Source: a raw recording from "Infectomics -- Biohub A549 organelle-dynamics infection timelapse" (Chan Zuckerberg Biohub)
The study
Live A549 human lung adenocarcinoma cells carrying fluorescent reporters were imaged in 3D over time on Mantis, a combined label-free and light-sheet microscope, under three conditions: uninfected (well B2), dengue virus at MOI 5 (B3) and Zika virus at MOI 5 (B4), 81 fields each.

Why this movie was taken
It is one field of the Zika well, from a collection made to record cell and organelle dynamics during infection; it was not chosen for what it shows. Left panel: fluorescence, green = CAAX-mScarlet (plasma membrane), magenta = H2B-IFP (nucleus). Right panel: label-free phase of the same field, one plane. No channel reports which cells are infected. There are 11 frames, 120 min apart, from 5 h to 25 h after infection (taking the archive's 'hours post perturbation' as the first frame); 0.260 µm per pixel. Fluorescence is the archive's projection, which may not span the cells' whole depth, shown at fixed contrast with gamma 0.7; the brightest parts can saturate. Bleaching, drift and focus are not corrected. Fields of one well can overlap, so they are not independent replicates.

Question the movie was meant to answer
Do the shape, membrane, nuclei, number or behaviour of cells exposed to Zika virus change between 5 h and 25 h, and if so how and when?

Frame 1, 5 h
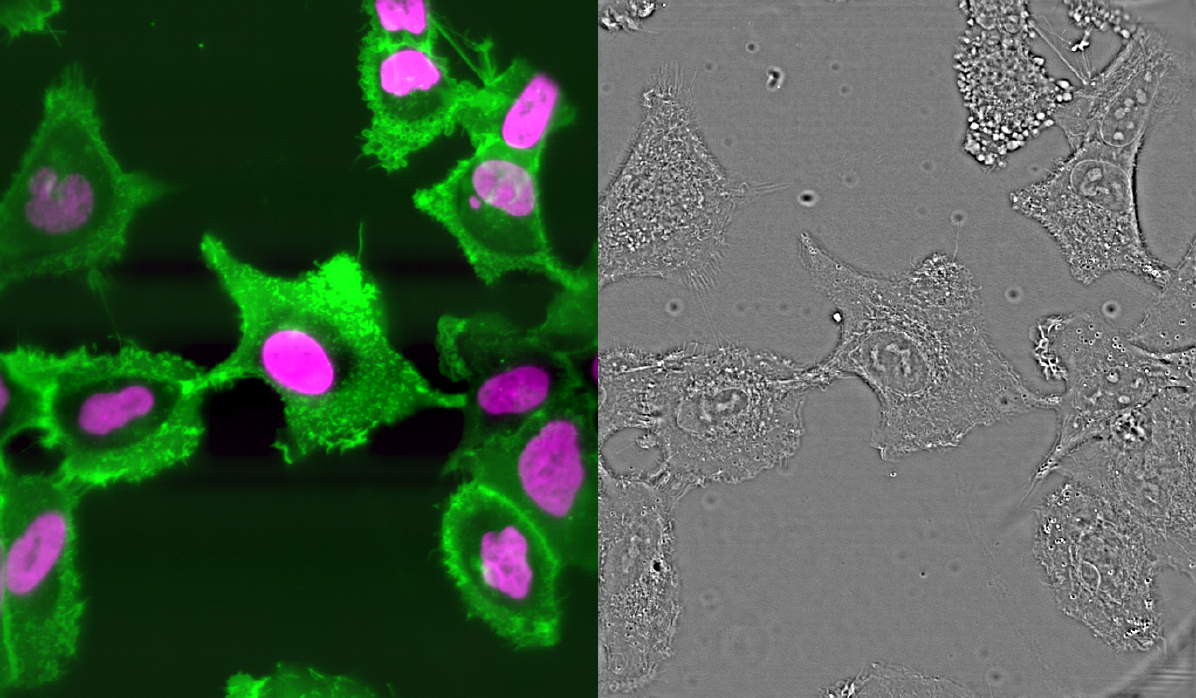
These A549 lung carcinoma cells adhere through a spread, actin-supported cortex. CAAX-mScarlet, lipid-anchored to the inner leaflet, reports the plasma membrane and its folds, while H2B-IFP reports chromatin. From other work, Zika virus enters by endocytosis and replicates on remodelled ER beside the nucleus; in A549 cells at lower dose, viral translation and replication surged at 12 to 16 h and titre rose from 16 h (PMC8265652). The experiment asks whether the cells change between 5 h and 25 h. At 5 h, entry and early translation are probably under way, but nothing here identifies infected cells.

Most cells are attached and in interphase: the central cell spreads several protrusions, touches neighbours through narrow arms, and carries short microvilli or ridges plus a membrane-dense patch, probably a ruffle. Phase shows nucleoli in several intact nuclei. The upper left cell differs: its notched nucleus has coarse, grainy H2B and shows no nucleoli in phase, possibly early prophase, although its thick body hides detail. The population is already uneven. At the top, a margin crowded with rounded, refractile, membrane-bounded blebs surrounds two bright, compact nuclei with a membrane-dense band between them, the upper one cut by the field edge; stress or a recent division could explain this. Several nuclei are lobed, and a neighbour has a small H2B body beside its nucleus, probably a micronucleus from an earlier faulty division. Such irregularities are common in cancer lines, so they form a baseline and cannot be credited to Zika.

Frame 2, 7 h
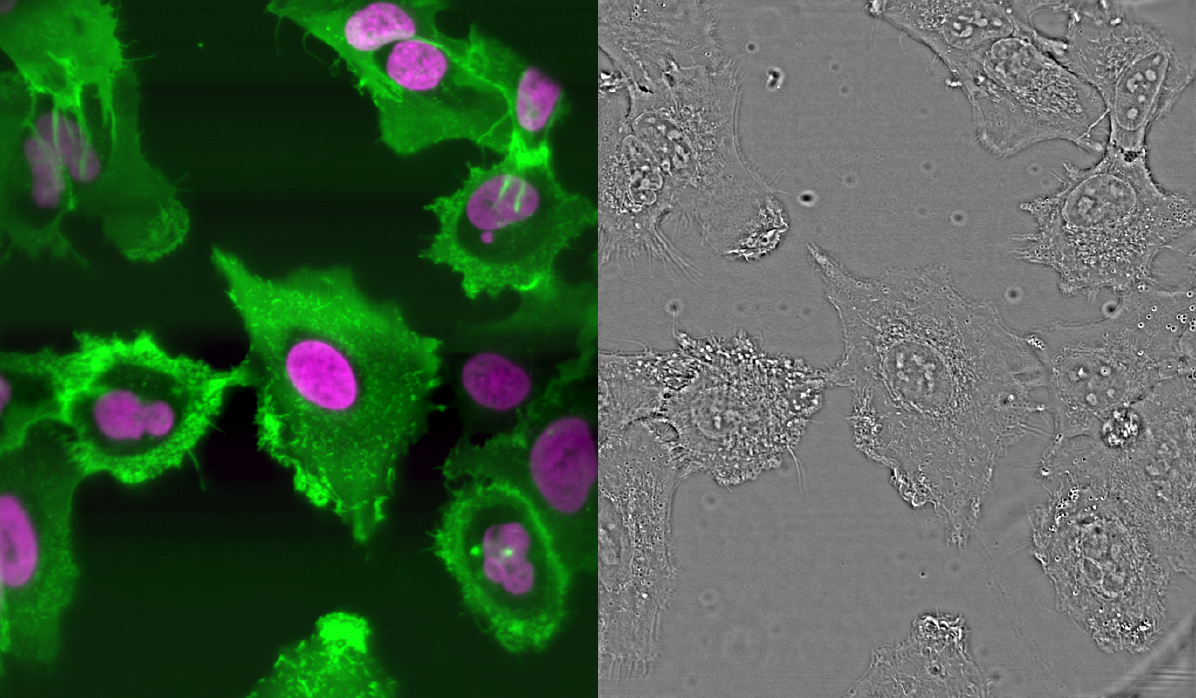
The upper left cell has probably divided: one grainy, notched nucleus at 5 h is now two smooth nuclei with nucleoli, in flat cells separated by a membrane seam. The pair's summed H2B signal matches the single nucleus before, about 56 units each time, as expected when one chromosome set pair is shared out. Mitosis was not caught, and a neighbour sliding in is not excluded.

Elsewhere the cells migrate and remodel their edges. The central cell disassembles its upper ruffle, loses its narrow arm toward the right-hand neighbour and gains a broader margin there. It builds new membrane folds along its lower left edge and extends a pointed protrusion beneath, probably through shifting Rac-driven actin assembly and adhesion turnover.

The upper blebbed margin, if I have followed it correctly, has flattened into a smooth sheet around two adjacent intact nuclei with clear nucleoli and a dense membrane band between them. Respreading after a recent division now fits well, and a dying cell is unlikely. The left-hand neighbour does the reverse, drawing in and roughening its margin.

The lower right cell has gained compact CAAX-mScarlet spots at its lobed nucleus, probably endocytosed membrane or overlying folds. The micronucleus persists. With spreading, retraction and probable division present and no visible death, nothing here points specifically to Zika.

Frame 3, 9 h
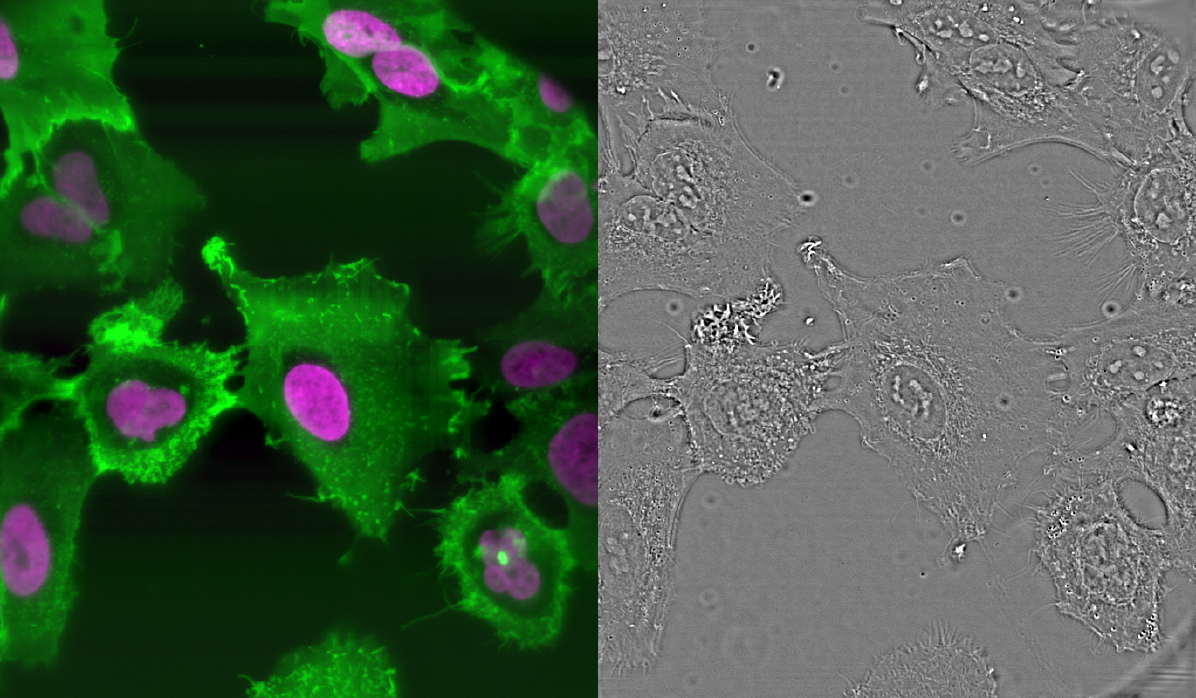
The cells keep crawling by building adhesions on one side and releasing them on the other. The central cell has dismantled its lower left folds, spread toward its right-hand neighbour and met it with short finger-like projections, while its upper left protrusion has narrowed to a stalk capped by crumpled membrane, probably a retracting arm with excess membrane. The cell that carried the micronucleus appears to have shifted about 17 µm to the right, leaving a fan of fine retraction fibres where its margin had adhered. Its micronucleus is no longer seen; the main nucleus may hide it, so loss is not established.

The left-hand neighbour, roughened at 7 h, now has a smoother body, with its refractile folds gathered into one upper ruffle or bleb cluster. This weakens any reading of its retraction as early death. The lower right cell's CAAX-mScarlet spots are now dominated by one, perhaps fused endocytic membrane. Nuclei remain intact, with no mitosis or clear Zika-specific change.

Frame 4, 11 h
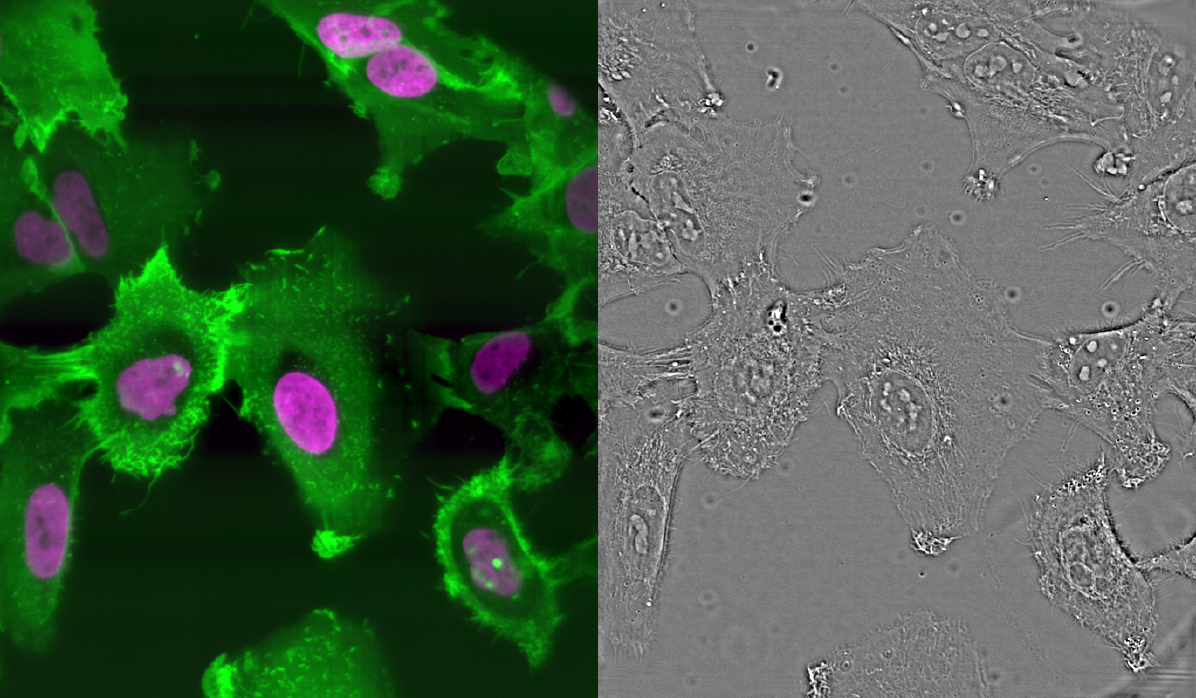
The central cell is trading narrow arms for a broad front: its crumpled upper stalk is gone, supporting a retracting arm, and a thin lamella spreads along its upper margin while its lower tip gathers into a knot of folded membrane. The tip probably crumples because contractile actomyosin pulls the edge in faster than its membrane is recycled. The nucleus has not followed the advance, so this is reshaping more than net migration. Similar knots cap the protrusion of the upper right cell and the tail of the lower right cell.

The left-hand neighbour has lost its bleb cluster and raised a pointed, microvillus-rich protrusion. Its contact with the central cell has broadened into a membrane-dense seam, probably overlapping or folded edges. CAAX-mScarlet spots now overlie its lobed nucleus too, perhaps endocytosed membrane. The right-hand neighbour has drawn in, opening gaps around it.

No nucleus fragments or condenses for mitosis. Retraction is widespread but reversible, with no uninfected comparison here to link it to Zika.

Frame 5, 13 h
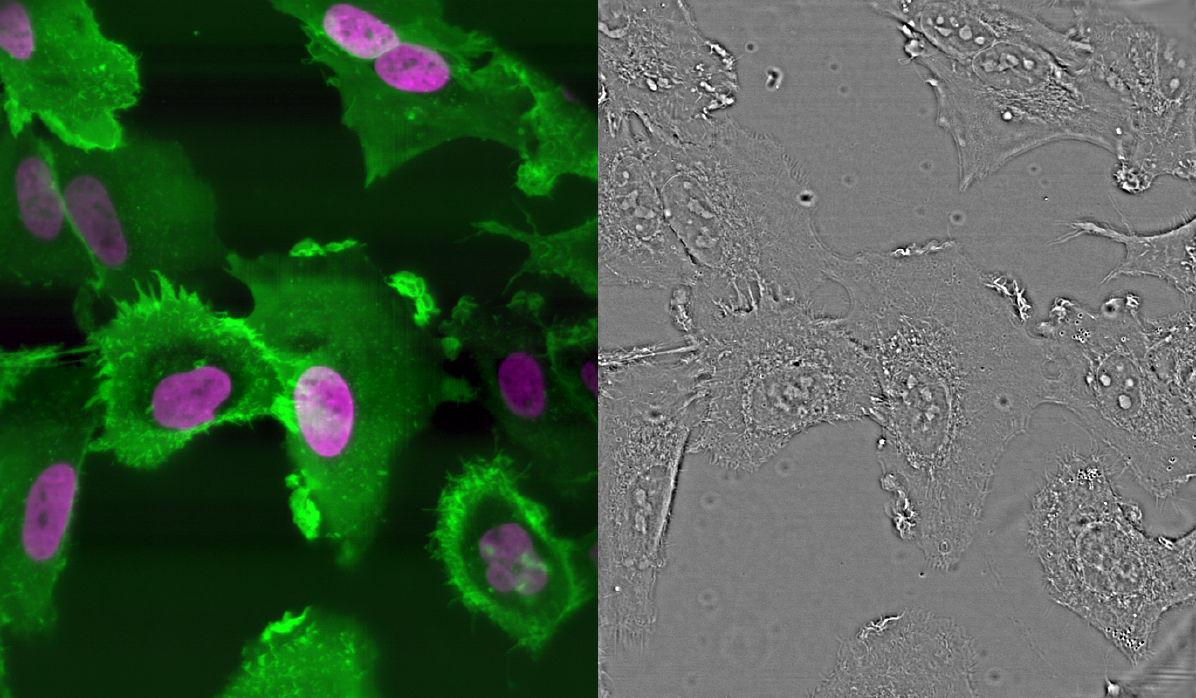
The left-hand neighbour is polarising toward the central cell: its nucleus has moved about 10 µm that way, its body tapers to a point of contact, and bristly fibres line the opposite margin. CAAX-mScarlet now overlaps the central nucleus beside this contact, probably because one cell's edge rides over the other. The neighbour's nucleus looks less lobed and its membrane spots have shrunk, consistent with a deformable nucleus changing shape under shifting cytoskeletal load.

The central cell's lower tip has smoothed and reached slightly further, while ruffles appear on its lower left side and upper margin. This weakens my 11 h reading of the knot as retraction; a transient ruffle fits better. The upper right cell's protrusion has likewise lost its knot.

The lower right cell's nucleus stays lobed and now covers about a quarter more area than at 11 h, with CAAX-mScarlet between the lobes, perhaps membrane in nuclear grooves. Phase does not show clear fragmentation, so apoptosis is not established. I see no mitosis or clear Zika-specific effect.

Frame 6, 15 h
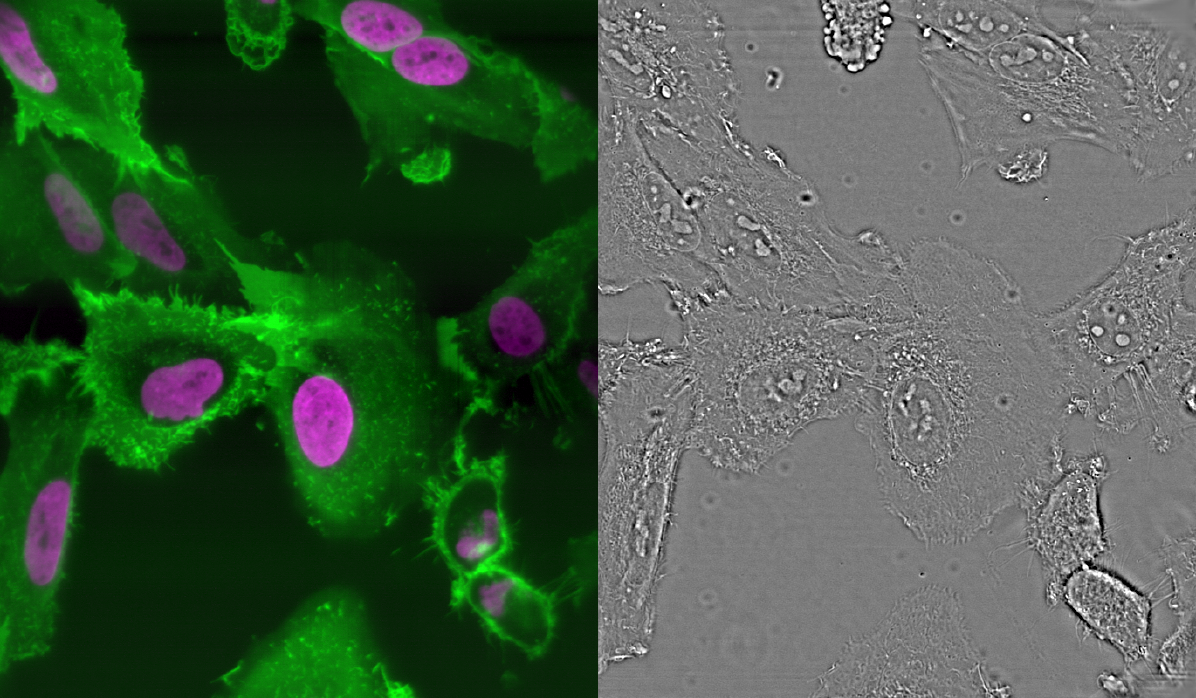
The lower right cell has apparently divided: where one large cell with a lobed nucleus sat at 13 h, two smaller cells now meet at a narrow junction, each with its own H2B mass. Mitosis and cleavage fit within two hours, although neither was caught. Retraction fibres around the pair mark where the mother had adhered, and the daughters' thick, refractile bodies suggest they have barely respread. This argues against my suspicion of apoptosis. Both daughter nuclei look small and misshapen, so segregation may have been faulty; Zika can disturb mitosis in other cells, but this nucleus was already lobed at 5 h.

The central cell has resorbed its ruffles and withdrawn its lower tip. CAAX-mScarlet no longer covers its nucleus, supporting an overlapping neighbour's edge. The upper left pair has migrated about 12 µm toward it and now touches it. A heavily blebbed cell has appeared at the top edge; stress, death or division are all possible.

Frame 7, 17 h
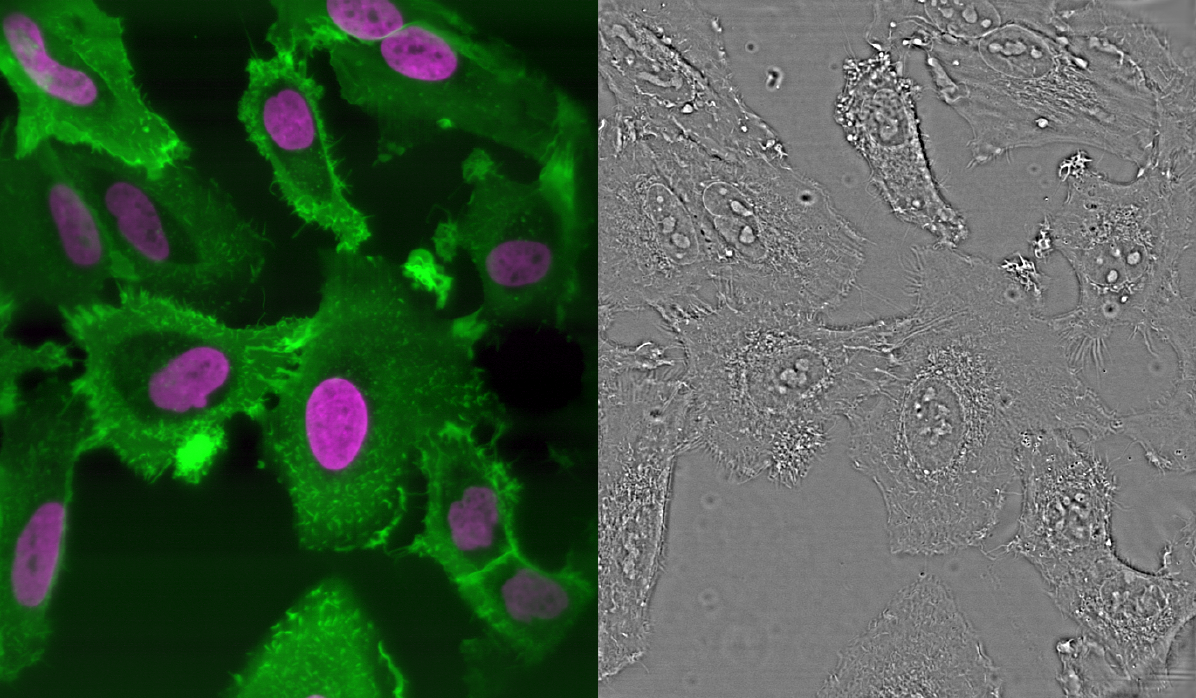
The two daughters are re-entering interphase: they have flattened and respread, nucleoli are visible in phase, and their H2B masses have expanded into fuller nuclei as chromatin decondenses and nuclei take up protein. A straight CAAX-mScarlet seam marks their shared border. This strengthens the case for division and weakens my suspicion of faulty segregation, since the small, misshapen nuclei at 15 h were probably still reforming. The upper one remains lobed, so an error is not excluded.

The blebbed cell at the top has moved into view as an elongated cell with one intact nucleus, blebs mainly at its upper end and a tapered tip close to the central cell's new upper extension. Death now looks unlikely; respreading fits better.

The left-hand neighbour's seam with the central cell has drawn out into finger-like strands, probably adhesions under tension, while a dense membrane ruffle or bleb cluster has formed on its lower margin. The upper left pair has pulled back from the central cell. None of this is specific to Zika.

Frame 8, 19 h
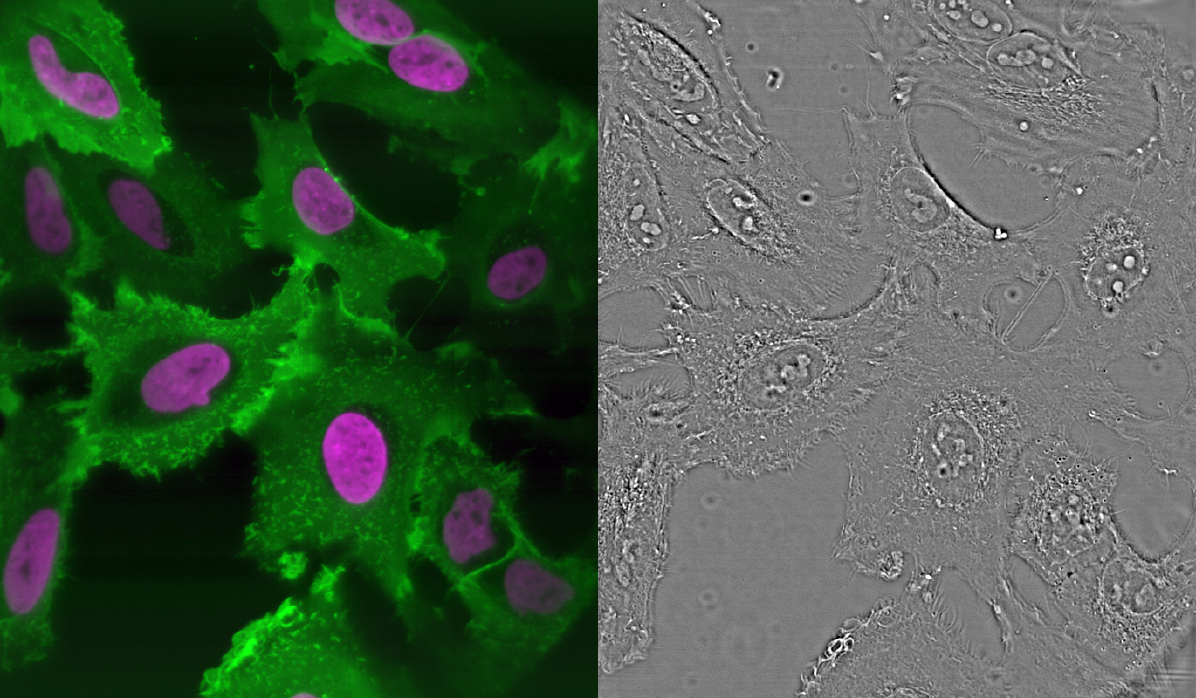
The formerly blebbed upper cell has respread. Its blebs are gone, its nucleus has travelled about 23 µm toward the central cell, and thin lamellae now reach both the central cell and the left-hand neighbour. Its smooth, concave right margin, with a thin CAAX-mScarlet rim, probably spans two adhesions under actomyosin tension. Its intact nucleus further supports reversible blebbing over death, whether or not it is infected.

The left-hand neighbour has dissolved its lower membrane cluster, so that was a transient ruffle or bleb patch. Its finger-like strands have become a broad, toothed, membrane-dense seam with the central cell, which weakens my suggestion that this contact was being pulled apart. The right-hand neighbour's membrane knots are gone too, while the bottom cell has built a new ruffle and met the central cell's lower edge.

The daughters remain paired and the upper one's nucleus is still lobed. I see no mitosis, death or clear vacuolation; spreading now dominates, with nothing specific to Zika.

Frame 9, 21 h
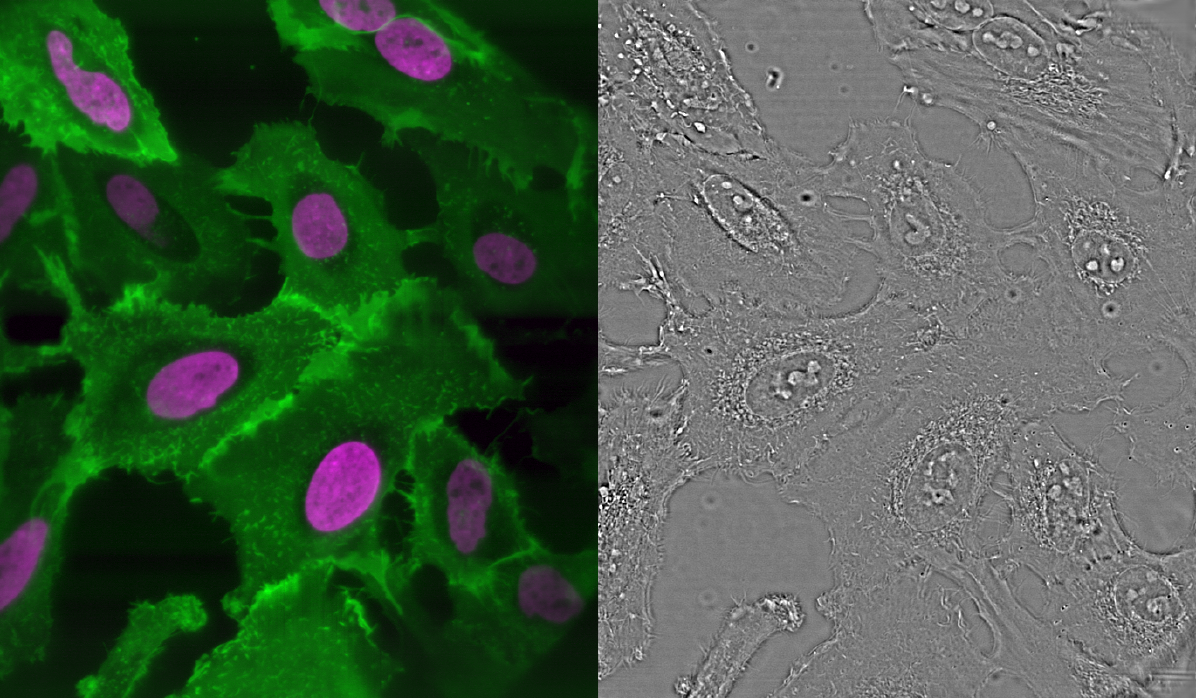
The cells are tightening their contacts as they spread. The central cell has grown a lamella along the left-hand neighbour's lower margin, so their toothed seam is now longer and straighter, probably as overlapping fingers resolve into a continuous junction. Its nucleus has shifted about 8 µm, mostly away from that seam, and its short surface ridges are sparser, perhaps because spreading draws on folded membrane. The bottom cell has advanced beneath it and formed a broad border, while the central cell's lower ruffle is gone. The upper cell has filled out its concave margin, so that tensed edge was temporary.

The daughters' nuclei have moved about 8 µm further apart across their membrane seam, and fine fibres link the upper one to the central cell.

The upper left cell has more refractile round bodies in phase, perhaps blebs or vacuoles. Its nucleus, already bent and narrow-waisted at 17 and 19 h, has not clearly changed. The round bodies are worth following, but one cell cannot implicate Zika. Its lower neighbour's H2B fills only part of the nuclear outline, probably a projection-depth effect. I see no death.

